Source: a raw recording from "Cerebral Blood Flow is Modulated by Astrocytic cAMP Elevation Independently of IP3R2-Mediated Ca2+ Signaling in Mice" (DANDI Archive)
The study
Astrocytes wrap the brain's blood vessels. The authors ask whether raising astrocyte cAMP changes vessel diameter, and whether that needs calcium release through IP3R2. Test mice carry bPAC, a bacterial enzyme that makes cAMP under blue light, in cortical astrocytes.

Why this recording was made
It is one of many, and nobody chose it for what it shows. It comes from the control group compared with the bPAC mice; what the controls received in place of bPAC is not stated. Awake male C57BL/6j mouse, 11 weeks, somatosensory cortex from above, one-photon macroscope. Left panel: fluorescence of Pink Flamindo in astrocytes, brighter as cAMP rises; vessels are dark and single cells are not resolved. Right panel: smoothed change from the first 18 s (mid-grey none, white +12%, black -12%). Blood volume, movement and bleaching also alter brightness; motion and bleaching are not corrected. The clip runs 0 to 119.2 s in 150 frames, about 0.8 s apart, each averaging 4 raw frames; it is an excerpt (raw frames 231-830 of 1600). Blue light is on from 18.9 to 19.9 s; the even flash then is light leaking into the camera. Scale not recorded; orientation may be rotated or mirrored.

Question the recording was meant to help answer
Does the astrocyte cAMP signal change after a blue-light pulse in a control mouse, and if so when and where?

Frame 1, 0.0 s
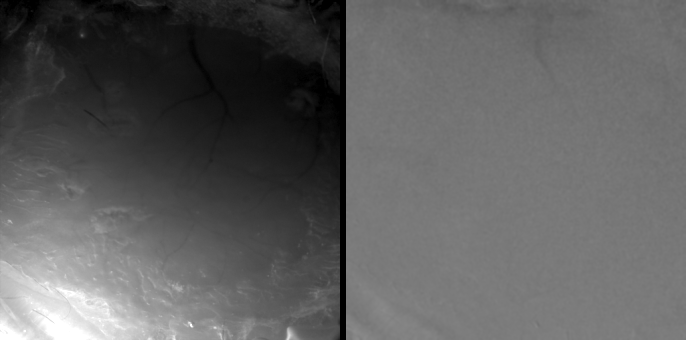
Astrocytes in the somatosensory cortex of this awake mouse tile the tissue and press endfeet onto its blood vessels, where they can sense transmitters such as noradrenaline and influence vessel tone. Inside them, adenylyl cyclases make cAMP and phosphodiesterases break it down, and Pink Flamindo reports the balance as a pooled glow from many cells. Haemoglobin absorbs light, so the branching surface vessel and its finer tributaries stand out as dark lines; the frame alone does not say whether they are arteries or veins. The much brighter edge of the field probably reflects uneven illumination or tissue outside the clear window rather than high cAMP.

In test mice, blue light would drive bPAC to make cAMP. This control asks what the pulse does without that enzyme, through native light responses, arousal or blood flow.

For now the astrocytes show no local patch of raised cAMP. The whole cortex starts about 1% below its 18 s average, and the trunk of the large vessel a further 0.5% below its surroundings. The extra darkness along a vessel suggests a little more blood there or slightly sharper focus than average, rather than falling astrocyte cAMP. An even shortfall of 1% across the field says little about cAMP, because it depends on what the reference period contains.

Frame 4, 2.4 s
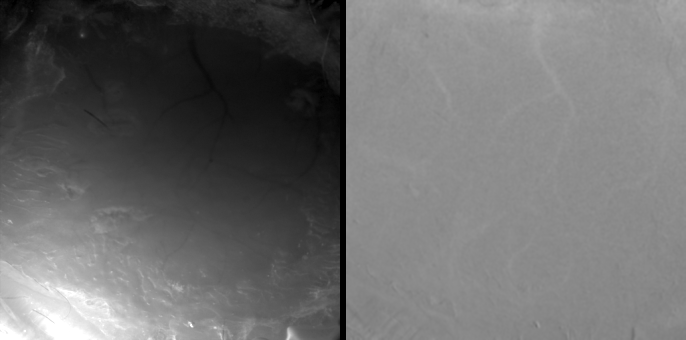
The brain has probably shifted slightly under the window as the awake mouse moved, and the astrocytes give no clear sign of a cAMP change. The cortex stays almost flat until 1.6 s. Within one frame, the whole field then brightens by a percent or two, with pale lines following the large vessel, its branches and several finer vessels at once. In the raw image those vessels look fainter and softer, as they would if the tissue moved out of focus and surrounding light spilled over them. A paired dark and light edge along a vessel near the window margin also points to displacement.

A brief fall in blood volume could likewise lighten vessels and tissue, but arterial constriction usually takes longer to build. A cAMP rise should favour astrocyte territory over vessel lumens. The same trunk has gone from darker to paler than its average, which strengthens the earlier blood-or-movement reading. The blue pulse is still over 16 s away, so this is spontaneous.

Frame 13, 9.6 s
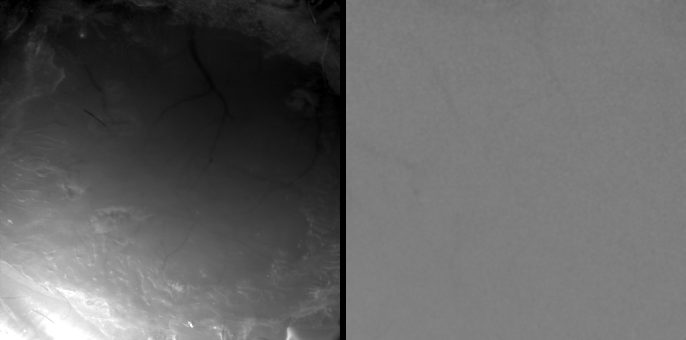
The mouse probably made a bout of movement in two pulses that has now ended, leaving its astrocytes without a detectable lasting cAMP change. Tissue and vessels brighten to a peak of about 2% at 3.2 s, when paired light and dark edges also appear on fixed-looking texture near the window margin, as expected if the brain shifts. The signal falls to about 0.7% at 4.0-4.8 s, climbs again to 1.6% at 5.6 s with the edges back, and fades from 6.4 s to near average by 8.0-8.8 s.

Pale vessels persist at 4.8 s with few such edges, so a focus change or a brief drop in blood volume may have contributed. Arousal can raise astrocyte cAMP through noradrenaline, but in other work 3-5 s of noradrenergic axon stimulation gave no significant Pink Flamindo signal and longer stimulation gave one that lasted tens of seconds (PMC6981284). A bout this short need not raise cAMP, and a rise that did occur should outlast it.

By 9.6 s the vessels are sharp again and marginally darker than average. That could mean slight refilling with blood, but the 18 s reference includes the bright bout, which makes quiet moments look darker.

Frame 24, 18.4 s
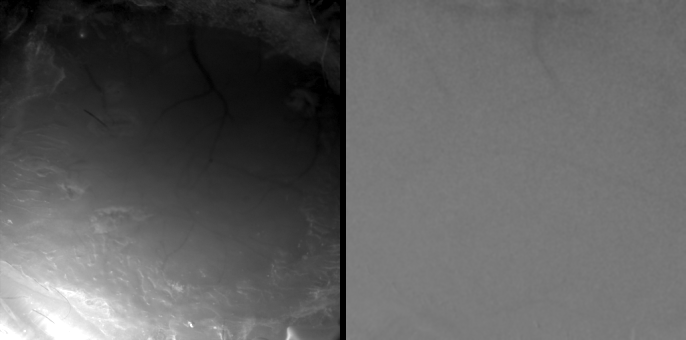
The cortex probably takes on slightly more blood just before the blue pulse, while its astrocytes show no distinct cAMP event. The tissue stays close to its average until about 12.8 s, then dims, most noticeably between 14.4 and 15.2 s, and remains roughly 1% low through 18.4 s. The trunk of the large vessel darkens more than its surroundings, and a long, fine vessel crossing the tissue also becomes faintly visible. Extra haemoglobin in surface vessels and the capillaries beneath would absorb light in this pattern.

Slow spontaneous vasomotion or renewed arousal could cause such filling; it comes rather late to be simple hyperaemia from the earlier movement. A small focus shift or bleaching may contribute, though bleaching alone would not pick out vessels. A modest fall in astrocyte cAMP under the vascular signal cannot be excluded.

The pre-pulse baseline is therefore drifting, so a later return toward mid-grey would not by itself show a cAMP response.

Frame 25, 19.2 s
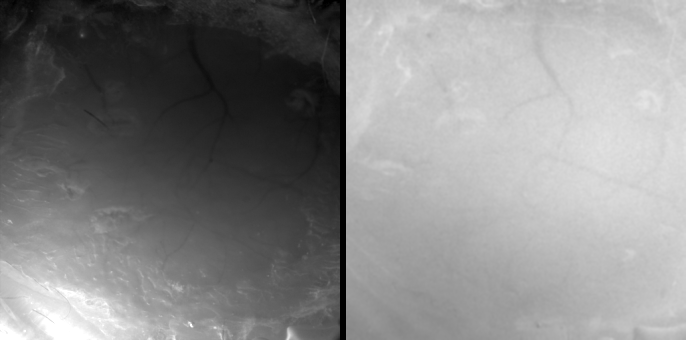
The blue pulse is now reaching the cortex, and nothing here shows that the astrocytes have made cAMP. Within one frame the field jumps by about 7 percentage points, from 1% below average to 6% above it overall and to 7% or more over much of the cortex, while the bright margin gains only 2-3 points. That fits the known leak of blue light into the camera: the same extra light is a smaller fraction where the tissue is already bright. A cAMP rise would need time for synthesis and would be expected to stay within sensor-bearing tissue.

The vessels support this reading. The large vessel, its branches and a long fine vessel brighten less than the tissue around them, probably because haemoglobin absorbs blue light strongly, so they need not have dilated. Pale patches of surface texture brighten more, as scattering material would. The margin texture shows no new paired edges, so the brain has not visibly shifted yet.

Any small, fast change in cAMP or blood volume would be hidden until the light goes off.

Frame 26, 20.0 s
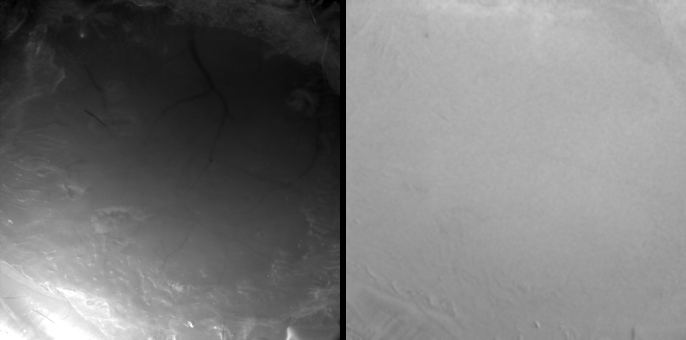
The cortex stays bright as the blue pulse ends, but leftover leaked light and a brain movement explain this better than astrocytes making cAMP. The field falls from about 6% to 3.5% above average, still some 4 points above its pre-pulse level. This averaged frame probably overlaps the end of the pulse, so part of the brightness is leak.

Paired edges have now appeared on the margin texture, as large as in the bout near 3 s, so the mouse probably shifted its brain. The two influences have opposite signs on vessels: leaked light leaves them darker than the tissue, whereas earlier movement made them paler. Added together they nearly cancel, which would explain why vessel lines almost vanish from the change map; it need not mean that the vessels stayed unchanged.

A direct effect of light on the sensor is possible but less needed. Pink Flamindo is built on mApple, and related red calcium sensors can brighten under blue light without their ligand (PMC13167472), yet in cultured cells blue light alone raised Pink Flamindo itself very little (PMC5544736). Native cAMP synthesis would probably build more slowly, though it cannot be excluded. The movement falls within about a second of light onset, so a startle is possible, as is coincidence.

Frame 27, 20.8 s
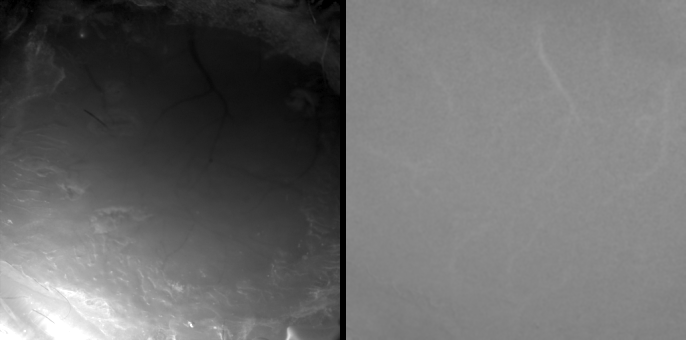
The astrocytes lose most of their raised signal within one frame of the pulse ending, which argues against a lasting cAMP rise. The tissue falls from roughly 4% to about 1% above average. cAMP made during the pulse would probably take longer to clear, so most of the residual at 20.0 s was probably remaining leaked light, a short-lived effect of blue light on the sensor, or movement.

The vessels now stand out as paler than the tissue. The trunk of the large vessel gains about 1% more than its surroundings, and its branches and several separate vessels follow faintly, reversing their darkening before the pulse. Less blood in them would do this, and could also leave the tissue slightly bright. Yet the pattern resembles the bout near 2.4 s, so a focus shift is as likely; the paired edges near the margin have faded, which argues against a sideways shift. Persistence would favour a vascular change, but would not by itself tie it to the light.

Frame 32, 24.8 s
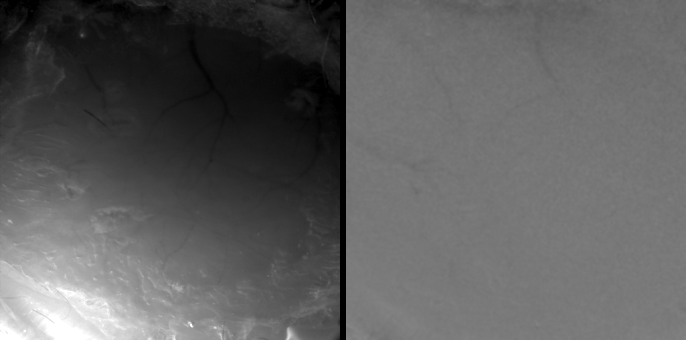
The astrocytes still show no cAMP rise about 5 s after the pulse, and blood probably begins to refill the cortical vessels. Tissue falls from roughly 1% above average to near zero by 22.4 s, holds through 23.2 s, then slips to about 1% below by 24.8 s, with no patch of astrocyte territory staying bright.

The pale vessels fade at 21.6 s and are gone by 22.4 s. That short life, with faint paired edges returning near the margin at 21.6 s, favours a brief movement or focus shift over constriction.

By 24.8 s the trunk of the large vessel, a branch and separate fine vessels are darker than the tissue, consistent with more haemoglobin absorbing light. Arousal or movement around the pulse could cause this filling, as could spontaneous vasomotion; refocusing may add to it. Because tissue and vessels looked much the same before the pulse, this need not be a response to light, and the general dimming is weak evidence for falling cAMP.

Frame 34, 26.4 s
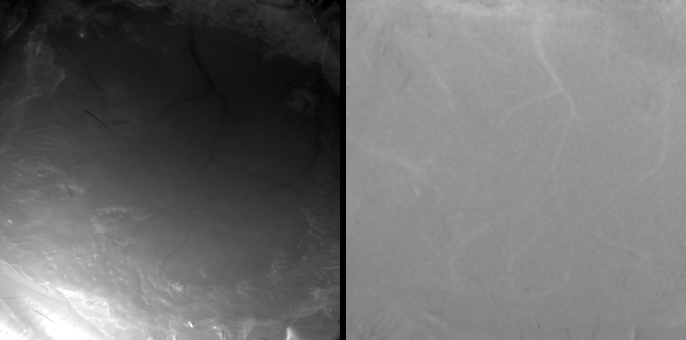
The mouse has probably moved again, shifting its brain out of focus, and this is a better explanation than astrocytes making cAMP. Tissue goes from about 1% below average at 24.8 s to slightly above at 25.6 s, when paired edges appear on the margin texture, and reaches roughly 2% above by 26.4 s. The large vessel's trunk gains a further 1-2%, and its branches, the vessel beside the far margin and several fine curved vessels turn pale together.

In the raw image those vessels soften, while some bright surface patches near the margins darken. Blur would produce both changes, whereas less blood alone would not dim those patches. Movement may still have displaced some blood, which would add to the paling.

The refilling suggested at 24.8 s did not continue, so refocusing may explain more of it. A similar bout came before the pulse, so nothing ties this one to the light. A small arousal-driven cAMP rise could be hidden beneath it; tissue staying bright after the vessels sharpen would support that.

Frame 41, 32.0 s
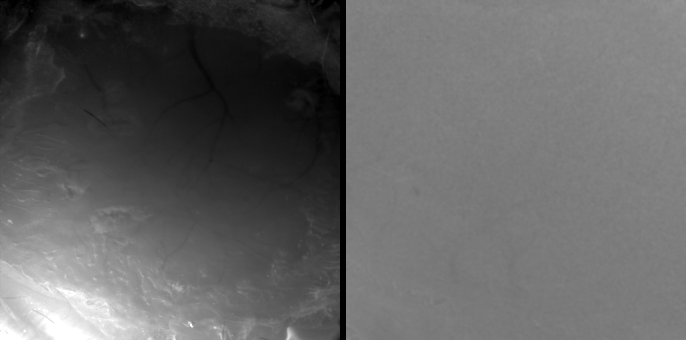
The mouse's movement probably continues until about 30.4 s, and its astrocytes keep no clear cAMP rise once it stops. Tissue and vessels partly recover at 27.2-28.0 s and brighten again from 28.8 s. They peak at 29.6 s, at about 2% over the field and 4% or more near the upper trunk, the strongest brightening so far apart from the flash. They are still pale at 30.4 s and fall to near average by 32.0 s. Paired edges on the margin texture accompany the bout and are nearly gone by 32.0 s.

Different vessels pale in turn: the curved ones far from the trunk lead at 26.4 s, but the trunk and vessels on the far side of the field stand out at 28.8-29.6 s while the curved ones fade, and a long fine vessel is still pale at 31.2 s. A brain that tilts as it moves, defocusing one region and then another, would do this; patchy changes in blood volume could add to it.

By 32.0 s the vessels are sharp and the tissue almost flat near average. That is perhaps 1% above the quiet level at 24.8 s, but the trunk is also less dark than it was then, so incomplete blood refilling or refocusing fits better than a small arousal-driven cAMP rise, which remains possible.

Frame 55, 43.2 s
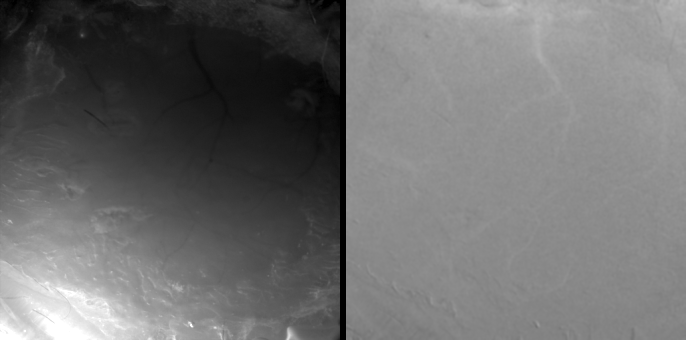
The cortex probably refills slowly with blood after the movement, then the mouse moves again; its astrocytes show no separable cAMP rise through 41.6 s. The tissue slips gradually from near average at 32.0 s to 0.5% below at 36.0 s and 1% below at 40.8 s. That decline, spread over about 9 s, is slow enough for fading cAMP, but the trunk of the large vessel darkens in step with it, from level with its surroundings to 0.5% darker. Returning blood or focus would link the two; falling cAMP alone would not darken a vessel.

A long fine vessel darkens earlier, from about 33.6 s, is clearest at 37.6 s and partly fades by 40.8 s, while the trunk is still darkening. Such slow, selective changes suit blood moving through different vessels better than refocusing. The fine vessel peaks about 7 s after the bout ended, as delayed hyperaemia might; spontaneous vasomotion also fits.

Paired edges return on the margin by 41.6 s and the field starts to rise at 42.4 s. At 43.2 s it reaches about 1.6% above average, nearer 3% beside the trunk; the trunk and many other vessels pale together, and the vessels soften in the raw image. That repeats the earlier bouts, so displacement and defocus remain likelier than astrocyte cAMP.

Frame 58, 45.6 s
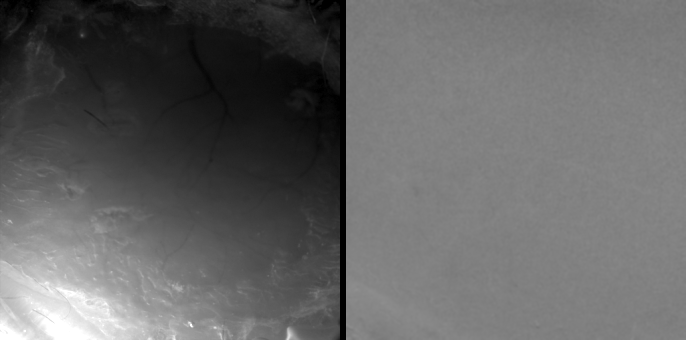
The mouse's movement probably lasts until about 44.8 s, and its astrocytes keep no distinct cAMP signal when it stops. The tissue stays between 1 and 2% above average from 43.2 to 44.8 s, and 2-3% beside the trunk, then drops close to average within one frame. An arousal-driven cAMP rise would be expected to outlast the movement.

The vessels change almost as fast. The large trunk and its side branch are pale at 43.2-44.0 s, and paired edges on the margin texture weaken at 44.0 s. At 44.8 s those edges return, the trunk fades, and a long fine vessel beyond its branches turns faintly pale, later than the others. A brain alternately shifting sideways and out of focus would explain most of this, though some blood may also have been displaced. By 45.6 s the trunk is sharp and matches the tissue, too quick a recovery for slow refilling alone.

Tissue by the trunk and nearby margin is slightly dark, too diffuse to assign to blood. If delayed hyperaemia follows these bouts, vessels should darken near 52 s.

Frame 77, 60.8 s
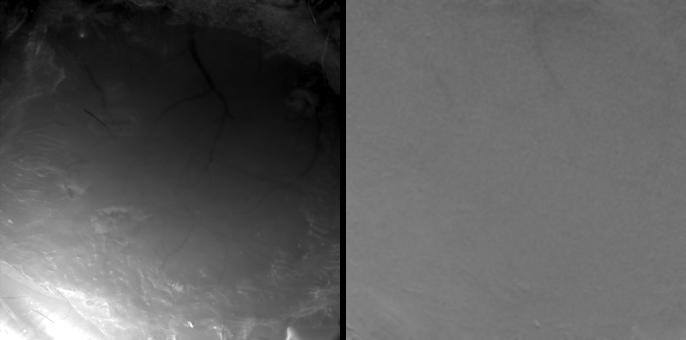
The mouse probably moves again near 49 s, and its cortical vessels fill and empty by small amounts around that bout; its astrocytes still show no cAMP rise about 41 s after the pulse. The large trunk darkens at once after 45.6 s and is darkest at 47.2 s, together with its branch and the distant curved vessels, while tissue sinks to 1.4% below average. Paired edges then appear on the margin texture at 48.0-48.8 s, tissue climbs to 1% above average at 49.6 s and the trunk turns pale and soft, as in the earlier bouts. All of this has reversed by 51.2 s.

The vessels darken again at 52.0-52.8 s, nearly match the tissue at 54.4-55.2 s, are dark at 56.0-56.8 s, fade by 58.4 s and are dark once more at 59.2-60.8 s. The darkening near 52 s cannot test delayed hyperaemia from the earlier bout, because another bout came between, and the deepest darkening arrived within about 2 s of movement ending. The later swings, 3-4 s apart and without clear brain shifts, suggest spontaneous vasomotion. In other work such oscillation in awake mouse cortex spans about 0.05-0.25 Hz (PMC12361817), and much of it is tied to small body movements (PMC8802326), so unseen fidgets could drive it here.

Tissue rises and falls with the trunk, as shared blood absorption or focus would make it. It ends about 1.3% low; capillary blood or bleaching could explain that, and a slight fall in cAMP cannot be excluded.

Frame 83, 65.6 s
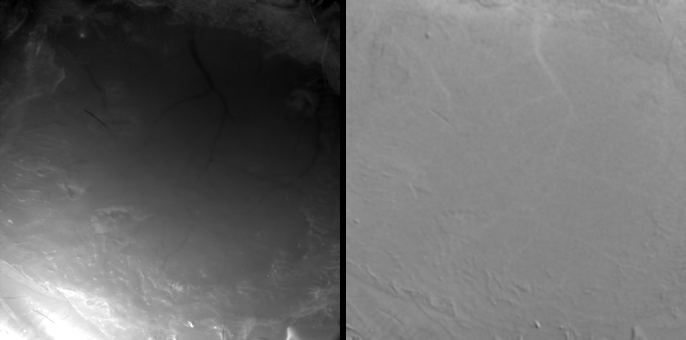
The mouse has probably begun another movement bout, displacing its brain, while the astrocytes show no distinct cAMP signal of their own. The cortex stays about 1-1.5% low with a dark trunk through 63.2 s. Within one frame the tissue then returns close to average, just as paired edges appear on the margin texture and the trunk's contrast starts to reverse.

Those edges weaken at 64.8 s, yet the tissue stays raised and the trunk pales further. A change in focus depth could do this without a sideways shift, though some blood leaving the vessels would also fit. By 65.6 s strong edges return, tissue reaches roughly 1-2% above average, and the trunk, its branches and a separate vessel are pale together and softer in the raw image.

Similar episodes have now started near 2, 20, 26, 42, 48 and 64 s, at irregular intervals of some 6-18 s. One began before the pulse and several long after it, so those at 20 and 26 s look like the animal's own activity. The brain shift at 20 s did fall within a second of the light, so a startle cannot be ruled out.

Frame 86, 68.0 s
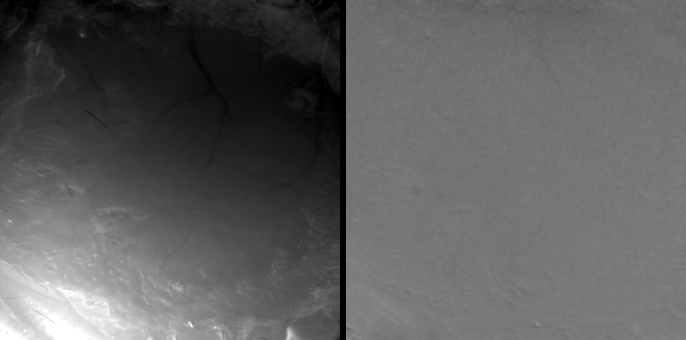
The mouse's movement probably ends by about 67 s, and its astrocytes keep no cAMP rise from it. The tissue is still slightly above average at 66.4 s, falls to near average by 67.2 s and reaches roughly 1% below by 68.0 s, about its level before the bout. A noradrenaline-driven cAMP rise would be expected to outlast such a short bout.

At 66.4 s the paired edges on the margin texture weaken while the trunk, its side branch and a long fine vessel remain pale, as they would if the brain stayed out of focus after most of the sideways shift had reversed. By 67.2 s the trunk matches the tissue, yet the fine vessel is still faintly pale. Uneven refocusing of a tilting brain or slower refilling of that vessel could explain this lag.

The trunk's upper part is faintly dark at 68.0 s, only a second or so after the bout. That is early for the delayed hyperaemia suggested before, so a return to the pre-bout state is the simpler reading.

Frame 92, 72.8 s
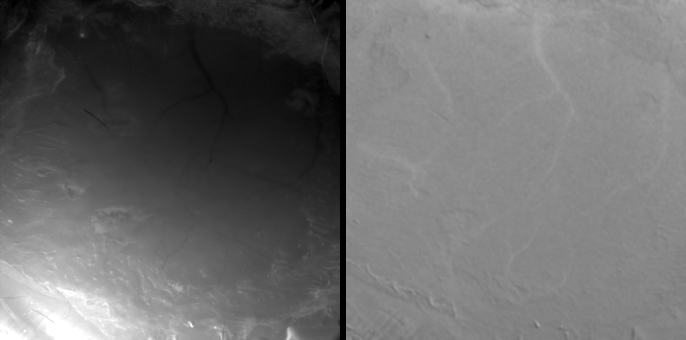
The mouse has probably started another movement bout, and its astrocytes show no cAMP signal separable from the shifting brain. The tissue sinks slightly after 68.0 s, to between 1 and 2% below average, while the trunk's upper part stays faintly dark through 71.2 s. A little extra blood could do this.

At 72.0 s the tissue jumps back to about average, with strong paired edges on the margin texture and the trunk just turning pale. By 72.8 s the tissue is roughly 1-2% above average; the trunk, its branches and the distant curved vessels are pale together and softer in the raw image. Sideways displacement followed by defocus explains this order better than cAMP synthesis, although blood may also have left the vessels.

This bout starts only about 8 s after the one near 64 s, much as the 48 s bout followed the one near 42 s, so the animal sometimes moves in close pairs of bouts. The new bout also masks any delayed hyperaemia due around 74 s.

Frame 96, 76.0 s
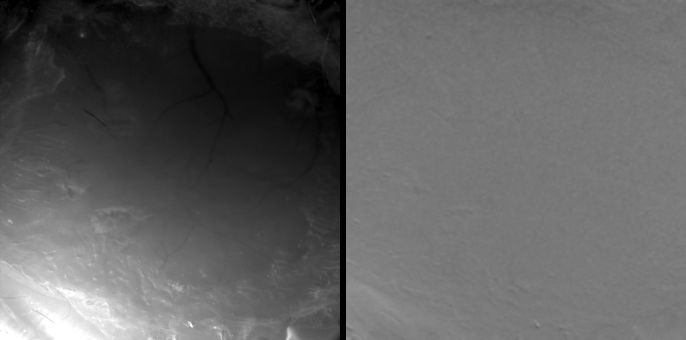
The mouse's movement probably lasts until about 74.4 s, and its astrocytes hold no raised cAMP signal afterwards. The tissue stays roughly 1-2% above average, with a slight further rise near the upper trunk at 74.4 s, then drops to about average by 75.2 s and slightly below by 76.0 s. cAMP made during the bout would probably clear more slowly.

The vessels recover in sequence: the distant curved ones and the trunk's branches fade from 73.6 s, while the upper trunk is still pale at 74.4 s, when paired edges strengthen on the margin texture. That again suits a brain tilting through focus. At 75.2 s only the upper trunk and a long fine vessel remain faintly pale, much as that vessel lagged at 67.2 s, so slower refilling could contribute.

By 76.0 s the trunk nearly matches the tissue rather than being darker, as it was before the bout. It may hold slightly less blood, or refocusing is incomplete; no delayed hyperaemia from the earlier bout shows yet.

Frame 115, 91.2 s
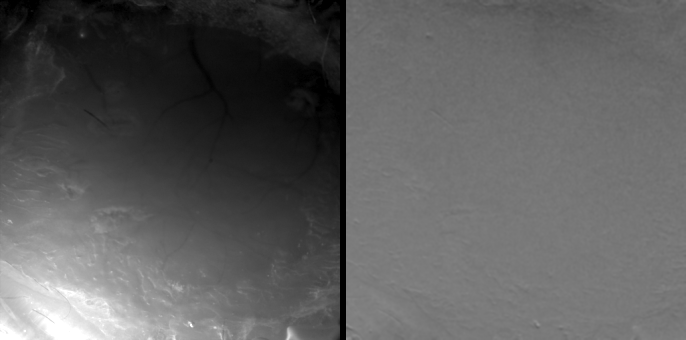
The cortex probably gains and loses small amounts of blood during a quieter stretch, while its astrocytes show no cAMP rise about 71 s after the pulse. As the last bout's effects fade, the tissue dims to between 1 and 2% below average. The upper trunk of the large vessel is darker than the tissue from about 77 to 85 s, with a partial lull at 79.2 s. It almost matches the tissue at 86.4-87.2 s, darkens again from 88.0 s to its deepest at 89.6 s, and nearly recovers at 91.2 s.

The first darkening begins within 2-3 s of the bout's end, as refilling or refocusing would, but its return without an obvious intervening bout favours spontaneous vasomotion. The tissue lightens slightly whenever the trunk does, as it would if both lose a little blood. Faint paired edges persist on the margin texture, but they come from a slow creep of the brain, with a small step near 84-85 s. They are no stronger at 86.4 or 91.2 s than in the frames around them, so sideways shifts do not explain the trunk's fading; small focus changes could.

The long fine vessel changes very little and shows no distinct episode of its own. The slow dimming still cannot be separated among blood, bleaching and a slight fall in cAMP.

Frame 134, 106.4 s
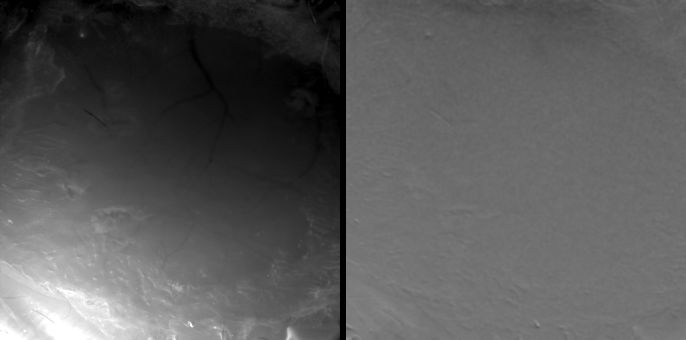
The mouse probably makes a brief movement at 102.4 s after a quieter spell in which its cortical vessels fill and empty slightly; its astrocytes show no cAMP rise about 86 s after the pulse. The large trunk and its side branch darken by 92.8-93.6 s, along with a vessel near the far margin. The trunk stays dark to 99.2 s and matches the tissue by 101.6 s. This several-second course suits spontaneous vasomotion, although a small focus drift could contribute.

Within the next frame the tissue climbs from 1.3% below average to only 0.3% below. The trunk, its branch and the vessel near the far margin turn pale and soft together, and the margin texture shifts slightly. That is the pattern of the earlier bouts, only shorter: by 104.0 s the tissue is back at 1.7% below and the trunk's paleness has gone. The long fine vessel is palest then, after the others have recovered, as it was late at 67.2 and 75.2 s. A delay that repeats suggests blood returns to this vessel later than to the trunk, though uneven refocusing remains possible.

Tissue settles again about 2% below average by 106.4 s without a clearly dark trunk. Surface-vessel filling therefore cannot account for all the dimming. Capillary blood, bleaching or a slight fall in cAMP remain possible, and its slow drift gives no sign of timing to the light.

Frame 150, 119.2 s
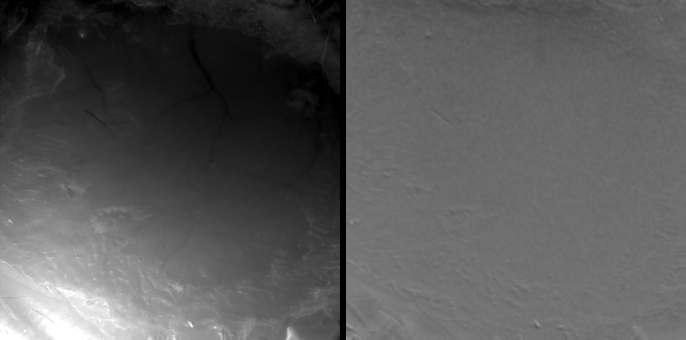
The mouse probably makes one more, weaker movement near the end, and its astrocytes still show no cAMP rise almost 100 s after the pulse. The tissue lifts from about 2% to just over 1% below average at 108.0-109.6 s, when the trunk is barely pale, and dims again by 111.2-112.8 s. From 115.2 s it brightens once more, to about 1% below average at 116.0-116.8 s, while the trunk, its branches and a separate curved vessel are pale together. By 118.4 s the trunk has recovered and the tissue is back near its low level.

Paired edges on the margin texture strengthen clearly at 115.2-116.0 s and the vessels soften, so displacement and defocus fit this episode as they did the earlier bouts; some loss of blood may add to it. The fainter lift near 109 s has little accompanying shift and could be mainly vascular. cAMP alone would not outline vessels.

Throughout the clip, no sustained brightening follows the light, so the pulse alone evokes no detectable cAMP rise here. Tissue brightness follows the trunk's contrast almost perfectly in time, which marks nearly all of its fast changes as movement or blood. A rise of about half a percent could still hide beneath these and the slow dimming, which may include bleaching.

